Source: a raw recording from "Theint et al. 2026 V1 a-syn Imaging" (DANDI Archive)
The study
Lewy body dementias involve alpha-synuclein aggregates in cortical neurons and impaired visual perception. Thy1-jRGECO1a mice were injected in primary visual cortex (V1) with alpha-synuclein pre-formed fibrils, which seed aggregates, or a control solution, then imaged awake through a cranial window over the following months.

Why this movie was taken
It is one of many recordings collected to compare spontaneous and visually evoked activity. The awake, head-fixed mouse faces a black screen, 5 months after injection; the file does not say which injection it got. Field: upper layers of V1, depth not given. Left: jRGECO1a fluorescence, a red calcium indicator that brightens when neurons and their processes fire; it does not report aggregates. Right: same field, dF/F against each pixel's 30th percentile in this clip, black 0% to white +60%, smoothed, dim pixels damped; faint flickering grain is photon noise. Pixels 1.1 µm (each panel about 410 µm wide). 150 frames, 0.4 s apart (four 10 Hz frames averaged), 0 to 59.6 s, excerpted from a recording of about 5 min. Rigidly aligned; motion in depth and bleaching uncorrected. No stimulus times. The excerpt may be uneventful.

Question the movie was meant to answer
Which cells or processes in this field change calcium spontaneously, when, how often, and are they active together or separately?

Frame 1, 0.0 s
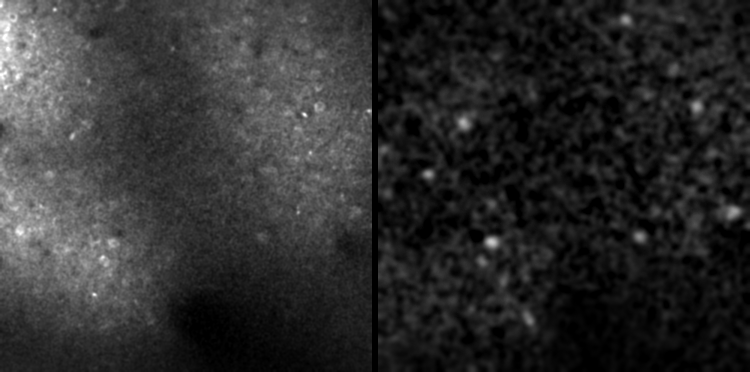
These are excitatory neurons in the upper layers of an awake mouse's visual cortex. Thy1 drives jRGECO1a mainly in pyramidal cells [PMC6181368], whose cell bodies sit in a dense felt of dendrites and axons, the neuropil. When a pyramidal cell spikes, voltage-gated channels admit calcium and the indicator brightens. Pumps and buffers then clear the calcium quickly: in mouse V1 the jRGECO1a signal halves in roughly 0.1–0.4 s [PMC6181368, PMC4846379], about one frame here. Several cell bodies appear as rings because the indicator is kept out of the nucleus. The broad dark areas are probably shadows of surface vessels, so quiet there may simply mean poor visibility. Small, intensely bright puncta are probably indicator accumulated in lysosomes, a known trait of jRGECO1a [PMC4846379], and they are not evidence of aggregates.

With only a black screen, activity should come mostly from recurrent, thalamic and arousal-related input. The experiment asks whether these cells fire alone or together; seeded alpha-synuclein could alter that, but this mouse's injection is unknown.

At the start, activity is sparse. About eight scattered, soma-sized spots stand out, several matching visible cell bodies, on neuropil only a few percent above its baseline. These cells share elevated calcium in this one frame, which does not establish a common drive: their onsets precede the clip, and chance overlap remains possible.

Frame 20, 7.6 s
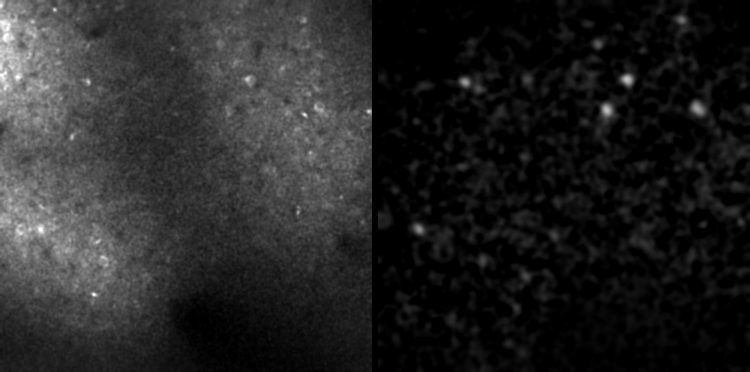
Different neurons take turns firing over this interval, and few stay active for long. Most of the starting set had dropped to baseline within about 2.4 s, as expected when spiking stops and calcium is cleared, and other structures then brightened briefly, including an upper-left pair at 4.0 s.

Several cells repeat. One ring-shaped cell on the right, raised at 0.0 s, peaks at 1.2–1.6 s, is quiet from 2.4 to 6.8 s, and is bright again now. An upper-right cell that fired at 4.4 s fires again at 7.2 s and is still bright, and a lower-left cell active at 1.6 and 3.6 s is raised again. A third right-hand cell, about 40 µm from that upper-right cell, rises only at 7.6 s. The three right-hand cells therefore overlap now with staggered onsets. Shared input could link them, but one overlap cannot exclude chance.

The neuropil was diffusely higher at 1.2 s, then fell by about 7% by 4.0 s. That could reflect a brief rise in local dendritic and axonal activity, though uncorrected movement in depth could do the same. The present somatic activity comes without such a rise, which suggests sparse firing rather than a field-wide burst.

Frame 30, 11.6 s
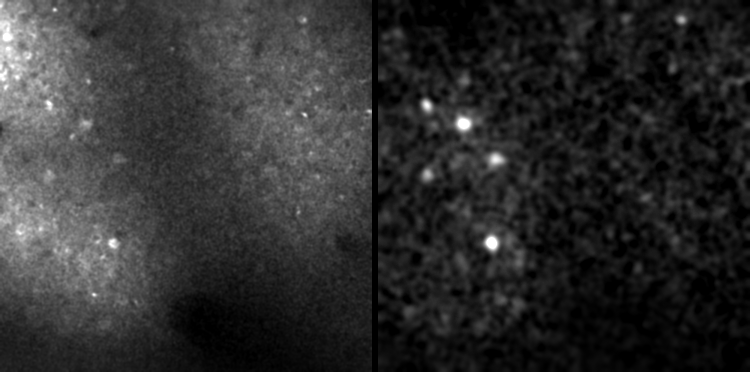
The upper-layer neurons mostly keep taking turns, but this interval ends with the tightest co-activation so far, and with a change of focal plane. One upper-left cell is bright at 11.2 s. Four more left-hand cell bodies jump from baseline together at 11.6 s, so the five span about 170 µm. Onsets this close could mean shared recurrent or arousal-related input. However, the fine texture of tissue away from any active spot also changes at 11.6 s, with under half a micrometre of sideways shift, so the brain probably moved in depth. Some of the five may be active cells carried into focus. Movement could also bring arousal-related drive, so the two explanations are entangled. The neuropil is about 6% higher than at 10.8 s, and either could raise it.

The earlier right-hand trio did not stay together: two cells had faded by 8.4 s while the third remained bright, weakening the case for a common drive. The lower-left ring-shaped cell active at 8.8 s is quiet now, while a neighbour about 18 µm away is among the five; the ring's outline is losing contrast, so this contrast in firing is not secure. Another lower-left cell fades after 8.0 s and fires again at 10.4 s.

At 9.6 s a cell fires within the dim central band, so that shadow does not hide all activity.

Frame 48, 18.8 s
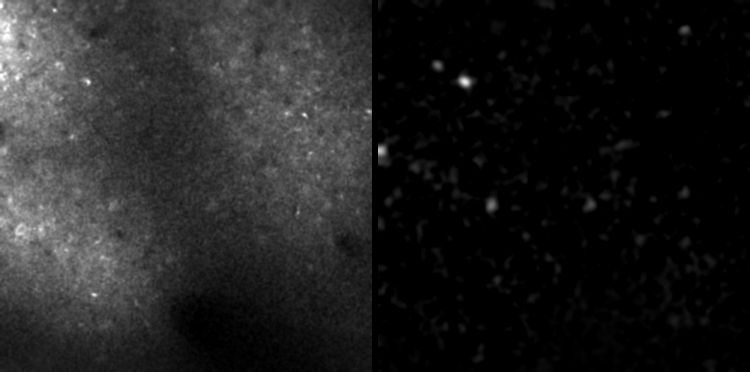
The tissue drifts back toward its earlier focal plane, and the left-hand group fades over the same seconds. At 12.8 s one of the five is brighter than at its onset while the others are dimmer or undetectable. Three of them rise again between 13.2 and 14.8 s, and only two are still raised at 15.2 s. The lower-left ring's outline stays weak until about 15.6 s and recovers at 16.0 s. New spikes probably contribute, because signals rise and fall while the tissue is still displaced, but the shift limits how far this group can be read as a synchronous ensemble.

The strongest single transients come from other cells: an upper-right cell at 13.2 s, a lower-left cell at 15.6 s and a right-hand cell at 16.0 s, each falling by 16.4 s. These look like separate short bursts.

One compact upper-left structure breaks the pattern of brief activity, staying bright in nearly every frame from about 14 s until now. It coincides with a punctum about 5 µm across in the raw fluorescence, smaller than a cell body, so it is probably indicator-rich material in better focus rather than a repeatedly firing soma. A neighbour about 35 µm away joins at 16.4–17.6 s and then fades.

The neuropil rises broadly at 17.6 s, most in the upper right, and is about 10% lower now. The compact structure stays bright through both states.

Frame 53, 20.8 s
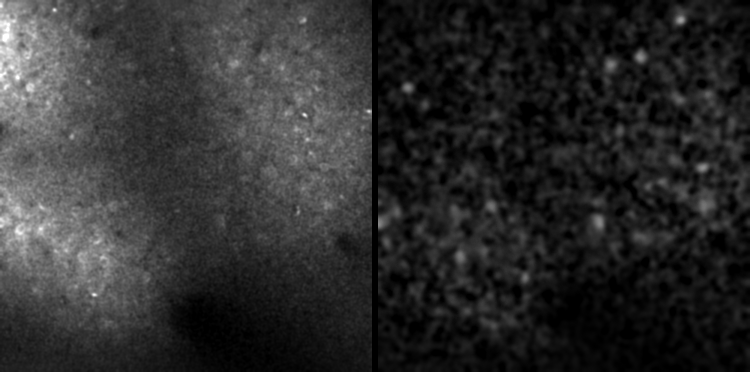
The neurons mostly fire one after another over this interval, now with a clear example of a single complete transient. A ring-shaped cell on the left, at baseline at 18.8 s, begins brightening at 19.2 s, peaks at 19.6 s, is faint at 20.0 s and is gone by 20.4 s. That brief rise and fall fit a short spike burst followed by calcium clearance, which halves this indicator's signal in about one frame. A second left-hand cell, about 75 µm away, fires at 20.0 s and fades; it was one of the five at 11.6 s, so it has fired anew. A neighbour of that one is raised at 20.8 s. This order need not mean one drives the next.

The compact upper-left structure halves by 19.2 s and fades over the next frames. An upper-right cell now lasts longest: it peaks at 20.0 s and is still raised, probably through repeated firing.

At 20.8 s several small spots, including an upper-right pair about 33 µm apart, are modestly raised on a broadly higher neuropil. One of the pair was already up at 20.4 s, and movement in depth remains possible, so this is weak evidence for synchrony.

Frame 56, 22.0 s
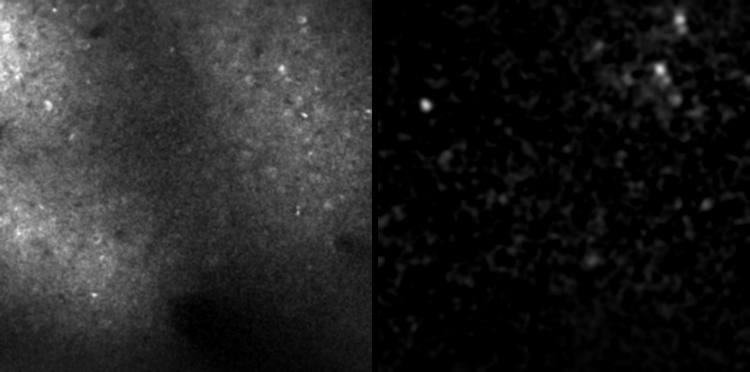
Two neurons about 260 µm apart now fire almost together, in the upper left and upper right. Each is only faintly raised at 21.6 s and stands out clearly at 22.0 s, when both also appear as bright cell bodies in the raw fluorescence. The upper-left one is a repeater: it was among the five at 11.6 s and fired at 20.0 s, so its new rise about two seconds later reports another spike burst. Shared input could explain the coincidence, but a cell that fires this often will overlap with others by chance.

The upper-right neuron belongs to a loosely active group with staggered timing. A neighbour about 38 µm away is brighter at 21.6 s and fading by 22.0 s, while two dimmer spots appear beside it. Nearer the top, two touching structures, either adjacent cells or one cell and its process, are raised together from 21.6 s. Faint local haze around the group may be active neuropil.

Most spots from 20.8 s fade by 21.2 s, including one of the 33 µm pair, weakening the case for synchrony there. Neuropil elsewhere falls, so a uniform brightening cannot explain the new signals, though a depth shift may contribute.

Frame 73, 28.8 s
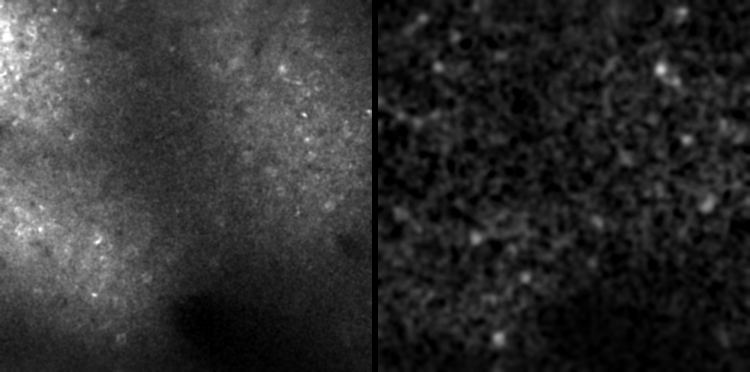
Several neurons seen earlier fire again, but not in the same combinations. The upper-left and upper-right cells that coincided at 22.0 s are both at baseline by 23.2 s. They return out of step: the upper-right partner peaks at 27.2 s, the upper-left cell at 27.6 s while the partner is already falling, and at 28.8 s the partner is bright again alone. This offset weakens the case for tight coupling, though looser shared drive remains possible.

A lower-left neuron is the most persistent, firing strongly at 22.8 s and again at 27.2 s and staying raised in most frames between. Probably it fired repeatedly, since one transient should clear sooner. A right-hand cell, by contrast, is raised from 23.2 to 24.0 s and faint by 24.4 s.

The whole field dips for about 0.8 s. Neuropil falls by about 10% between 24.0 and 24.8 s, no cell stands out at 24.8 s, and both recover by 25.2 s. A pause in network drive or a brief movement in depth could do this. Even the persistent lower-left cell vanishes and returns, so the change was not confined to neuropil.

At 28.8 s the neuropil is broadly higher and many spots are modestly raised, including a lower-left ring-shaped cell. Tissue detail has also changed, so a shift in depth may explain part of this apparent co-activation.

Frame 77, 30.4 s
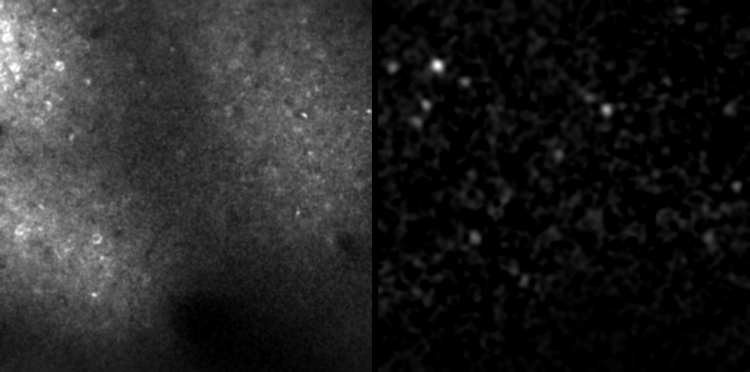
The neurons hand over again: the 28.8 s set clears, a second set peaks around 29.2–29.6 s, and an upper-left group is active by 30.4 s. The bright upper-right cell is dimmer at 29.2 s and nearly gone by 29.6 s, and a low left cell follows a similar course, as expected once spiking stops. Near the top, two structures about 23 µm apart rise together at 29.2 s, but one fades at once while the other stays bright until 30.0 s. A cell in the dim central band and one at the far right also rise at 29.2 s and decline over the next second.

The ring-shaped upper-left neuron rises at 30.0 s and brightens strongly at 30.4 s, when four neighbours within about 80 µm are weakly raised. Shared local input is possible. Neuropil has fallen, so no general brightening explains them, but cell outlines look sharper, so a depth shift may contribute.

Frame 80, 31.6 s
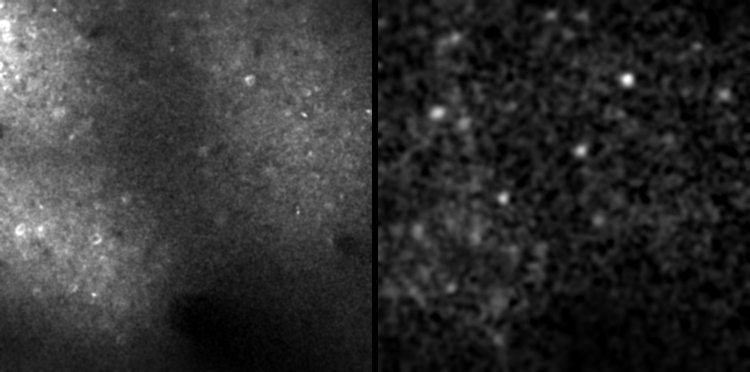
Firing passes through the upper-left group one cell at a time, then reappears as a looser, more widespread set. The ring-shaped neuron that led at 30.4 s is already falling at 30.8 s, when one of its weakly raised neighbours peaks. That neighbour is almost certainly active in its own right, but the staggered peaks argue against a single synchronous local burst. A lower-left ring-shaped neuron climbs more slowly, from 30.4 s to a peak at 31.2 s, probably through added spikes, and is faint by 31.6 s.

Three cells, one in the upper right and two bordering the dim central band, rise together: all are weakly raised at 31.2 s and clearly bright now, across roughly 190 µm. Shared input is plausible, though one episode cannot exclude chance. Another upper-left spot, new at 31.6 s, lies about 15 µm from the 30.8 s cell, so it is probably a different neuron.

Neuropil is broadly higher, especially lower left, and upper-left cell outlines have vanished, so a depth shift may contribute to these changes.

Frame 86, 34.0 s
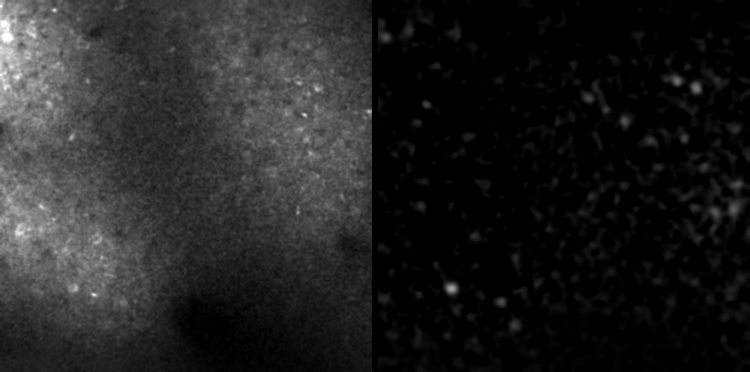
The neurons keep handing activity on, with a loose lower-left cluster forming within this interval. The three cells that fired together at 31.6 s dim by 32.0 s; only one, beside the dim central band, clearly recovers at 32.4 s, so their coupling did not last. The ring-shaped upper-left neuron that led at 30.4 s fires again, rising and fading around a strong peak at 32.4 s. A lower-left cell also peaks then, with a faint streak that could be its dendrite. It fades as a neighbour about 27 µm away rises, peaking at 33.2 s.

By then several cells along the lower-left edge are active on raised neuropil, some already up at 32.8 s. Shared local input is plausible, but they part quickly: one persists to 33.6 s, while another weakens then and is bright again at 34.0 s, probably from new spikes. A ring-shaped cell brightens newly among them at 33.6 s.

By 34.0 s neuropil has dropped steeply, mostly on the left. Network quieting or a depth shift could explain this, but that re-firing cell and an upper-right pair still stand out.

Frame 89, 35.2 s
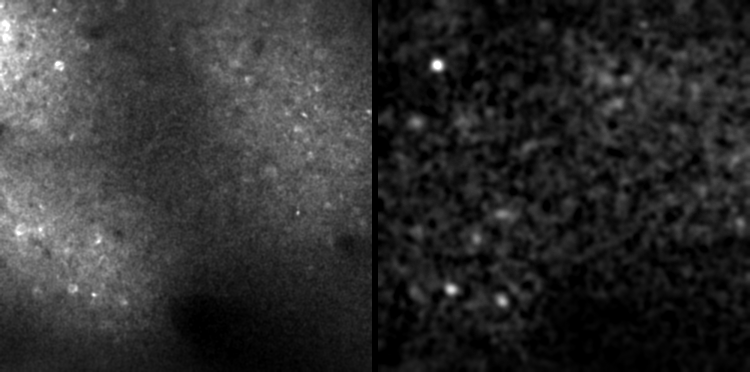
A ring-shaped upper-left neuron fires the strongest transient of this interval. It is faint at 34.4 s, jumps by 34.8 s and is still very bright now, with its cell body standing out clearly in the raw fluorescence. That steep rise and sustained peak fit a burst of several spikes. It is the same neuron that fired at 30.4 and 32.4 s, so this is its third burst within about five seconds. It starts alone, since its neighbours stay near baseline.

Two lower-left neurons about 56 µm apart, both raised at 34.0 s, are much dimmer or at baseline at 34.4–34.8 s and rise together by 35.2 s. The brighter one lost more than half its signal by 34.4 s, a normal rate for this fast indicator, so its return probably reports new spikes. The joint rise is a modest hint of shared input.

The upper-right pair fades from 34.4 s while different small spots appear nearby. Neuropil recovers from its low, first on the right and then across the field. Renewed synaptic activity could do this, but changed tissue detail on the right makes a depth shift a serious alternative there.

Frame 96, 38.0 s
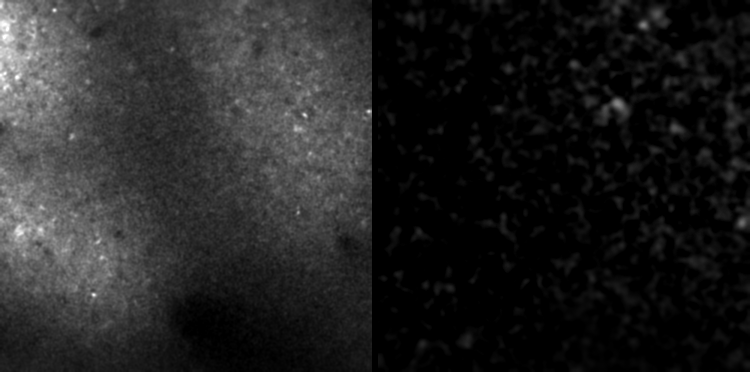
Single neurons dominate again, and the interval ends in a lull, mostly on the left. The ring-shaped upper-left neuron, very bright at 35.2 s, falls to about a third by 35.6 s and to baseline by 36.0 s, a decline that ordinary calcium clearance can explain. At 35.6 s two other neurons about 230 µm apart, one on each side of the field, rise sharply from weaker signals. Shared input could explain this, but their neighbours do not join, and they separate at once. Both are dimmer at 36.0 s; then the upper-right neuron fires a second, equally strong burst at 36.4 s while the left one stays weak.

A lower-left ring-shaped neuron fires between these, bright at 36.0 s, still raised at 36.4 s and faint by 36.8 s. The upper-right neuron keeps a weak signal until about 37.2 s. Another lower-left cell rises briefly at 37.6 s, with broader neuropil signal.

By 38.0 s that neuropil has dropped steeply and left-side cell outlines are weaker, so quieting and movement in depth cannot be separated. A small upper-right cluster, already raised at 37.6 s, still stands out.

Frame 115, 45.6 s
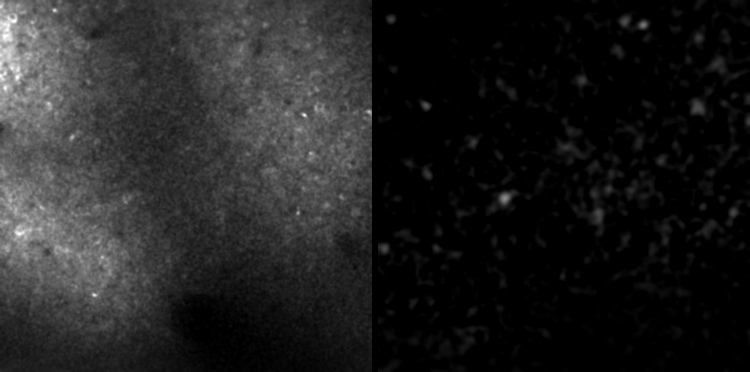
The neurons fire sparsely, with a single brief shared rise in the middle of the interval. A lower-left ring-shaped cell is raised at 39.2 s, with its body clear in the raw fluorescence, strongest at 40.0 s and weaker at 40.4 s. A top-right structure is the most persistent, raised from 39.6 to 42.4 s and peaking at 40.0 s, probably through repeated firing. Neuropil is very low at 40.8 and 41.6 s, when only a few small spots remain.

At 43.2 s neuropil is raised across most of the field and about six left-hand cells stand above it. They include the ring-shaped cell and an upper-left cell also active at 40.4 s, so both have probably fired anew. Arousal-related or recurrent input could drive this, although depth movement may add to the diffuse part. The diffuse rise is gone within 0.4 s, yet two of those left-hand cells remain bright at 43.6 s and an upper-right cell peaks, so their signals do not depend on the general brightening. At 44.4 s a different lower-left cell dominates.

At 45.2 s an upper-left neuron that has fired repeatedly in this clip brightens briefly, together with a cell near the left corner. Now a cell bordering the dim central band is brightest. The top-right structure is active again, yet did not stand out at 43.2 s: even the broad episode recruits selectively.

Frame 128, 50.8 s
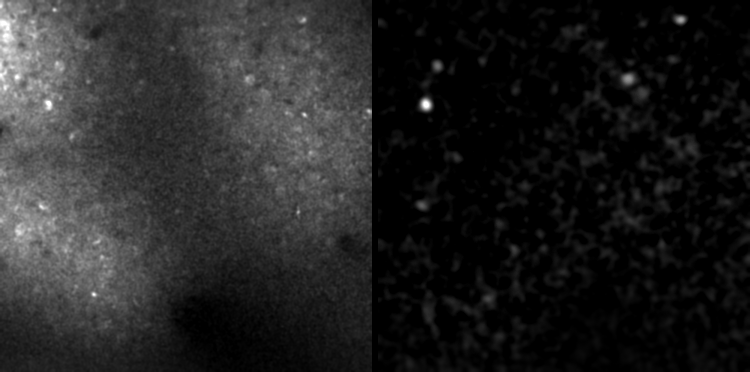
The interval's clearest event is a near-joint firing of left-hand neurons at 49.6 s. An upper-left cell, a lower-left ring-shaped cell and another lower-left cell all peak in that frame, within about 140 µm. The upper-left cell and one lower-left cell were already rising at 49.2 s, while the ring joins only at 49.6 s. Shared local input is plausible, though three active cells can coincide by chance. They then separate as a neighbour of the upper-left cell, about 20 µm away, takes over: both are bright at 50.0 s, and the neighbour alone reaches a higher peak at 50.4 s and is still the brightest cell at 50.8 s, with its body standing out in the raw fluorescence. It is the repeater that fired at 22.0 and 45.2 s. Two upper-right cells about 90 µm apart are also clearly raised now, one already faint at 50.0 s, so their onsets may be staggered.

Before this, single cells dominated. The compact upper-left structure is bright from 46.0 to 46.8 s, together with its punctum in the raw fluorescence, so better focus may explain it. The cell bordering the dim central band stays intermittently raised until 48.4 s, and the lower-left ring is active at 48.0 s.

Neuropil rises from very low at 46.4 s to a broad high at 48.0–49.6 s and is low again by 50.4 s. Arousal-related input or a depth shift could each produce that diffuse rise.

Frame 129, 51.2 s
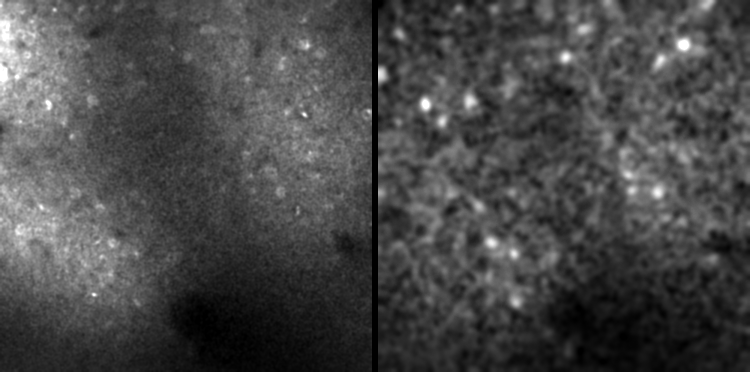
The field switches within 0.4 s from a few active neurons to the broadest apparent co-activation so far. More than fifteen soma-sized spots on both sides stand out at 51.2 s, against about half a dozen in a typical frame, while fluorescence rises by about a fifth everywhere, even over the vessel shadow. The spots include an upper-right cell, now among the brightest, with an elongated neighbour that may be a soma and its process, a right-hand pair about 28 µm apart, and a lower-left cluster. A shared recurrent or arousal-related input could recruit cells and neuropil this widely.

The brain also moved in depth at this moment. The fine texture of inactive tissue changes between 50.8 and 51.2 s, much as it did at 11.6 s, and new ring-shaped bodies appear in the raw fluorescence. Fixed bright puncta have barely moved, so a sideways shift does not explain the exchange. The two upper-right cells active at 50.8 s have dropped out completely, whereas transients in this clip usually keep about half their signal after one frame. Some of the new spots may therefore be cells brought into focus rather than cells that just fired. The upper-left neuron stays bright through both states, so its signal probably reflects continued or recent spiking.

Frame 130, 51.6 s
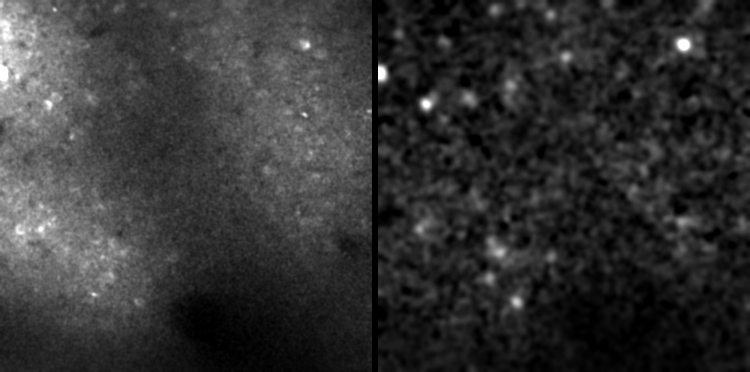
The diffuse rise halves within 0.4 s while the set of visible cells changes, so the episode is shrinking but not over: more than a dozen spots still stand out. The upper-right cell is brighter than before as the surrounding neuropil falls, and its body now stands out more clearly in the raw fluorescence. Continued spiking probably sustains it, although better focus could contribute. Its elongated neighbour has vanished, which weakens the suggestion that they were one soma and its process, but a process could have slipped out of focus.

The brighter cell of the right-hand pair, about 28 µm apart, is also gone, along with nearby ring-shaped outlines in the raw fluorescence. This indicator can fall by half in a frame, but the loss of the outlines points to further movement in depth. The tissue has not returned to its earlier focal plane, so part of the apparent co-activation is probably an exchange of cells in view, and true synchrony remains unproven.

The upper-left neuron stays bright, and lower-left cells are partly exchanged, one staying bright. A structure at the left edge brightens; sideways motion of under half a micrometre is too small to bring it in, so it probably entered focus, fired, or both.

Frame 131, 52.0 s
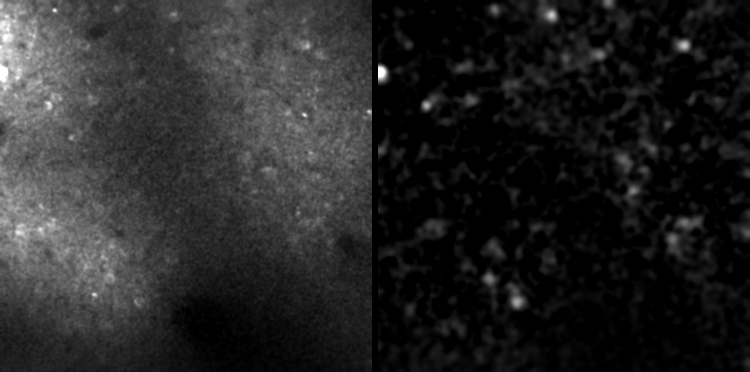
The diffuse rise is over after about 0.8 s, but the tissue still sits in its new focal plane, so the two changes have different time courses. The brief part could be real network and neuropil activity accompanying a movement, while the lasting part is displacement; a short extra swing in depth cannot be excluded. Excitatory cells in V1 respond to running less often in darkness than during visual stimulation, 28% against 47% in one study [PMC5030095], so arousal might recruit only part of the population here.

The two most active neurons are winding down. The upper-left neuron, bright since 50.0 s, and the upper-right neuron that outlasted the peak both dim but remain above baseline. This partial fall fits calcium clearance after spiking slows. A cell near the top, weak at 51.6 s, brightens clearly, probably from new spikes. Two lower-left cells hold their signal while a brighter neighbour fades, so even nearby neurons stop separately.

Neuropil drops across the field, and on the right several small spots are modestly raised, including two about 26 µm apart. More spots than usual still stand out. The left-edge structure is at its brightest, which sub-micrometre sideways motion does not explain; a cell brought into focus is more likely.

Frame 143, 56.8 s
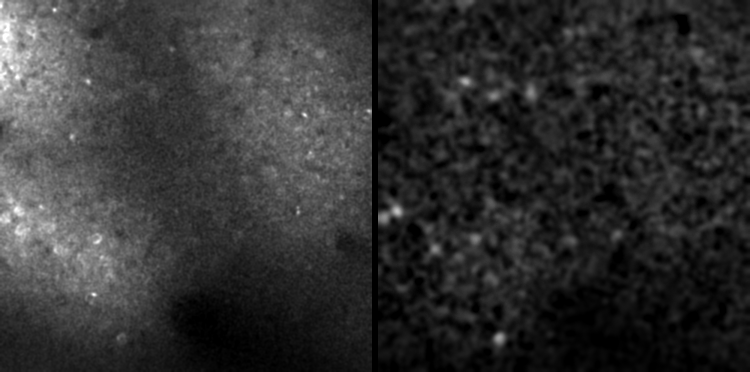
The network slides into its deepest lull of the clip, then recovers within about 0.8 s. The upper-right neuron is faint by 52.8 s and the top cell is gone by 53.6 s, when neuropil falls to baseline on the right while a few lower-left cells persist. Over the same seconds the tissue drifts back from the focal plane it took at 51.2 s. By 54.8–55.2 s fluorescence is about 12% below its usual level and almost nothing stands above baseline. At 56.0 s neuropil is raised nearly everywhere, and still is now. Less, then renewed, recurrent or arousal-related input could explain this, but ring-shaped outlines have sharpened on the left, so a depth shift may contribute.

One compact upper-left structure stays faintly raised through the lull and peaks at 56.0 s. It is the sustained punctum-like one from 14–18.8 s, and a neighbour about 35 µm away again joins it. A ring-shaped cell near the bottom, raised at 54.4 s and undetectable at 55.2 s, is bright again, either from new spikes or from a return to focus. Two left-edge cells about 15 µm apart are newly raised. The earlier left-edge structure faded through 53.6 s, brightened again at 54.4 s and vanished by 54.8 s. It appeared with the displacement and went as the tissue settled, which fits a change of focus, though added firing is possible.

